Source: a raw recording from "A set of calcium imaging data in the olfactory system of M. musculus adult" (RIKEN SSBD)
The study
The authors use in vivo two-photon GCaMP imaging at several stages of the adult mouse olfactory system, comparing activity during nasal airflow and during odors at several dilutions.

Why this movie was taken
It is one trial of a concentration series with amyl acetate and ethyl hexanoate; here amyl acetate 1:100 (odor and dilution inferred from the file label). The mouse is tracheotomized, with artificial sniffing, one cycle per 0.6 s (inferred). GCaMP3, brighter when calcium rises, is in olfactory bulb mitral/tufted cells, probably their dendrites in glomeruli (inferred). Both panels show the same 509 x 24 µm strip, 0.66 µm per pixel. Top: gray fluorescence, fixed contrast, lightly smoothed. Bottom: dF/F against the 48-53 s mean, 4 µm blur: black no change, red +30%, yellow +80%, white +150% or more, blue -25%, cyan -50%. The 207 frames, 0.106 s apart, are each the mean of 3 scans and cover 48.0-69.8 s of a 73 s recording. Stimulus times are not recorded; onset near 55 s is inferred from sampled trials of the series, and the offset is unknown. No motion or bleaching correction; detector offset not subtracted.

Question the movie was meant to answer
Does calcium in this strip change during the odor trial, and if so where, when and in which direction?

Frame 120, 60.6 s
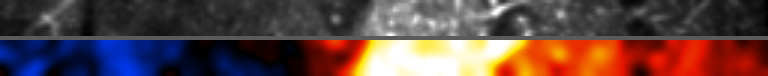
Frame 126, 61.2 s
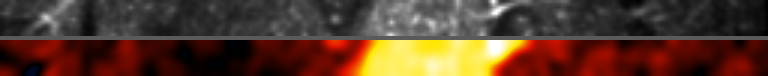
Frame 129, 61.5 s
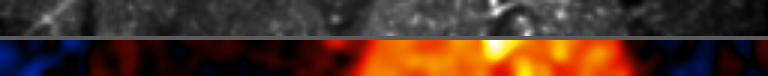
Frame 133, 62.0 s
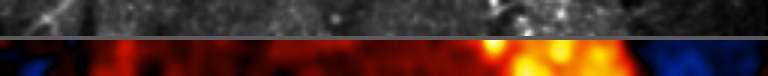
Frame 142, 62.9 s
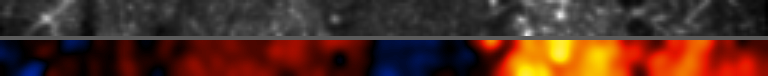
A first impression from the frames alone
Half-cycle phase shift that seems to build over two or three sniffs around odor offset. The middle's post-odor peaks come when the end stretch and the branching process's territory are low (clear at 65.6 s, opposite at 66.0 s), although all are paced at 0.6 s. The peak times in the notes (60.0, 60.7, 61.4, 62.1, 62.7 s, then 0.6 s spacing) imply intervals near 0.7 s for about three cycles. The delay therefore seems to grow from about zero to 0.3 s across offset and then lock. This is tentative, because one frame is 0.106 s. A gradual slip to near antiphase suggests that the airflow phase driving these tufts changed. They may fire between pulses, when odor or depolarization block is briefly relieved, or receive delayed inhibition. In other work mitral and tufted cells prefer different sniff phases, so a change in which cells dominate is also possible.

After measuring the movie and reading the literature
One glomerulus slides half a sniff late
In one trial with a strong odor, one small region of a mouse olfactory bulb brightened later with each artificial sniff, slid just over half a cycle in about five sniffs, and kept the new timing until the recording excerpt ended; it did not do this in four other trials, and why it happened is untested.

The large slip is a single case: one of seven territories, in one of five trials, in one mouse. No repeat at this dose, airflow trace or input signal was available, so its cause is untested.

Artificial sniffing pulses air through the nose every 0.6 s. Amyl acetate 1:100 strongly excites the right part of the strip from 55 s. One glomerulus-sized patch (T5) peaks about 150 ms into the 0.598 s clock until 58.5 s. Then each peak comes later: intervals lengthen to 0.62, 0.63, 0.68, 0.68 and 0.75 s before returning to 0.6 s. By 61.5 s the peak lies at 499 ms and stays there to 68.7 s. The first reader saw this correctly, but it takes about five sniffs and starts roughly two seconds before the inferred odor end, while T5's mean response collapses.

The pixels support it. All 27 blocks within T5 slip, by 309-404 ms, and bright spots and dim neuropil agree. The falling baseline, image motion and three-scan averaging do not create it. The pump is not the cause: T4 holds its phase to 60.3 s while T5 moves. Two components with fixed phases, including excitation plus growing inhibition, would nearly cancel and move the phase backwards; the rhythm moves forward and keeps most of its amplitude. More complex mixtures remain possible.

Other territories are not perfectly still. The end stretch drifts 40-50 ms during odor and further, at low amplitude, near offset; T1 wanders by tens of milliseconds; T2 and T3 are too weak in odor to judge.

In four other trials T5 does not slip like this. At 1:2700 and 1:8100 it holds phase, moves ~50 ms at offset and falls nearly silent. This is compatible with a need for strong odor but does not prove it. The neighbour T4 returns late after odor in both weaker amyl acetate trials, and T7 drifts late in one ethyl hexanoate trial.

Adaptation or partial block by strong drive is my leading inference, at 35-40%. It fits the timing; it does not explain why the late phase is held for seconds, nor why the end stretch, which adapts more, slips little. Inhibition or lingering odor could maintain the late state.

The nearest opened paper reports delays of 4-24 ms with adaptation; inverted post-odor activity across glomeruli is also known. What remains new is the size, the passage beyond half a cycle and the persistence. The likely source paper, which concerns phase coding, could not be read, so novelty is provisional. Full-rate scans with airflow and repeats at 1:100 would decide.

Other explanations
1. Pump or airflow timing changed everywhere: very unlikely (~2%). T4 stays at 160-167 ms to 60.3 s while T5 slips; T1 wobbles but returns.

2. Two fixed-phase components cross-fading (mitral to tufted, ON to OFF, or early excitation plus growing inhibition at one fixed phase): disfavoured (~10%). Two positive fixed phasors can only move through the shorter arc; the data go through the longer one, with amplitude 0.22-0.36 where the simulation gives 0.11. One spatial mode holds 91% of T5's rhythm, the next 1.6%, so no second group is resolved, though intermixed cells would not be. Three or more components, a drifting component or nonlinear calcium remain open (~25%).

3. Lingering odor flushed by clean air: may hold the late phase; cannot start the slip at 58.7 s unless delivery failed early (~15%).

4. Phasic inhibition of a tonically active patch after odor: the trough (about 180-240 ms) coincides with T1's peak. It explains the final state, not the slide by itself (see 2). Fast post-odor rise speaks mildly for pulsed excitation (~10%).

5. Artefact (~2%): falling baseline, motion, averaging, all tested.

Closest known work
Nearest opened: PMC4672005. In awake mouse mitral/tufted spikes, adaptation from first to seventh sniff delays excitatory responses by a median 4.1 ms (sharp responses 15-24 ms). Same direction and same sniff count. Left as new: the size (~350 ms), passing half a cycle, and staying late after odor.

PMC13066794 (passages opened): glomerular mitral/tufted OFF responses are anticorrelated with ON and persist; no sniff-phase slide in the passages read.

PMC7378796 (passages opened): mitral and tufted cells prefer different sniff phases and odors shift mitral phase, usually an advance; ours is a progressive delay.

PMC11908152 (passages): non-monotonic glomerular responses at high concentration. PMC3610170 (passages): sniff-by-sniff habituation modelled as amplitude. PMC6397952, PMC8474650: concentration change and bulbar adaptation. None showed a phase slide in the passages read.

Not readable: PMC6666444 (Lecoq 2009, adaptation at high concentration) and Iwata 2017.

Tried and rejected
False slip from decaying baseline: simulated fixed phase stays at 149-162 ms. Two-source cross-fade: wrong amplitude and direction. Subregions slipping at different times: 27 of 27 blocks agree. Three-scan averaging: a simulated fixed rhythm stays at 149 ms; a simulated slide is recovered. Motion: 0.6 s component <=0.07 display px; a slow ~0.5 px sideways drift across the movie is too small to matter; no repeated frames (first motion run failed). Crude deconvolution keeps the T5 shift. T5 slip in four other trials: not found. Not possible: unaveraged scans, airflow trace, 1:300 and 1:900 trials, a repeat at 1:100.

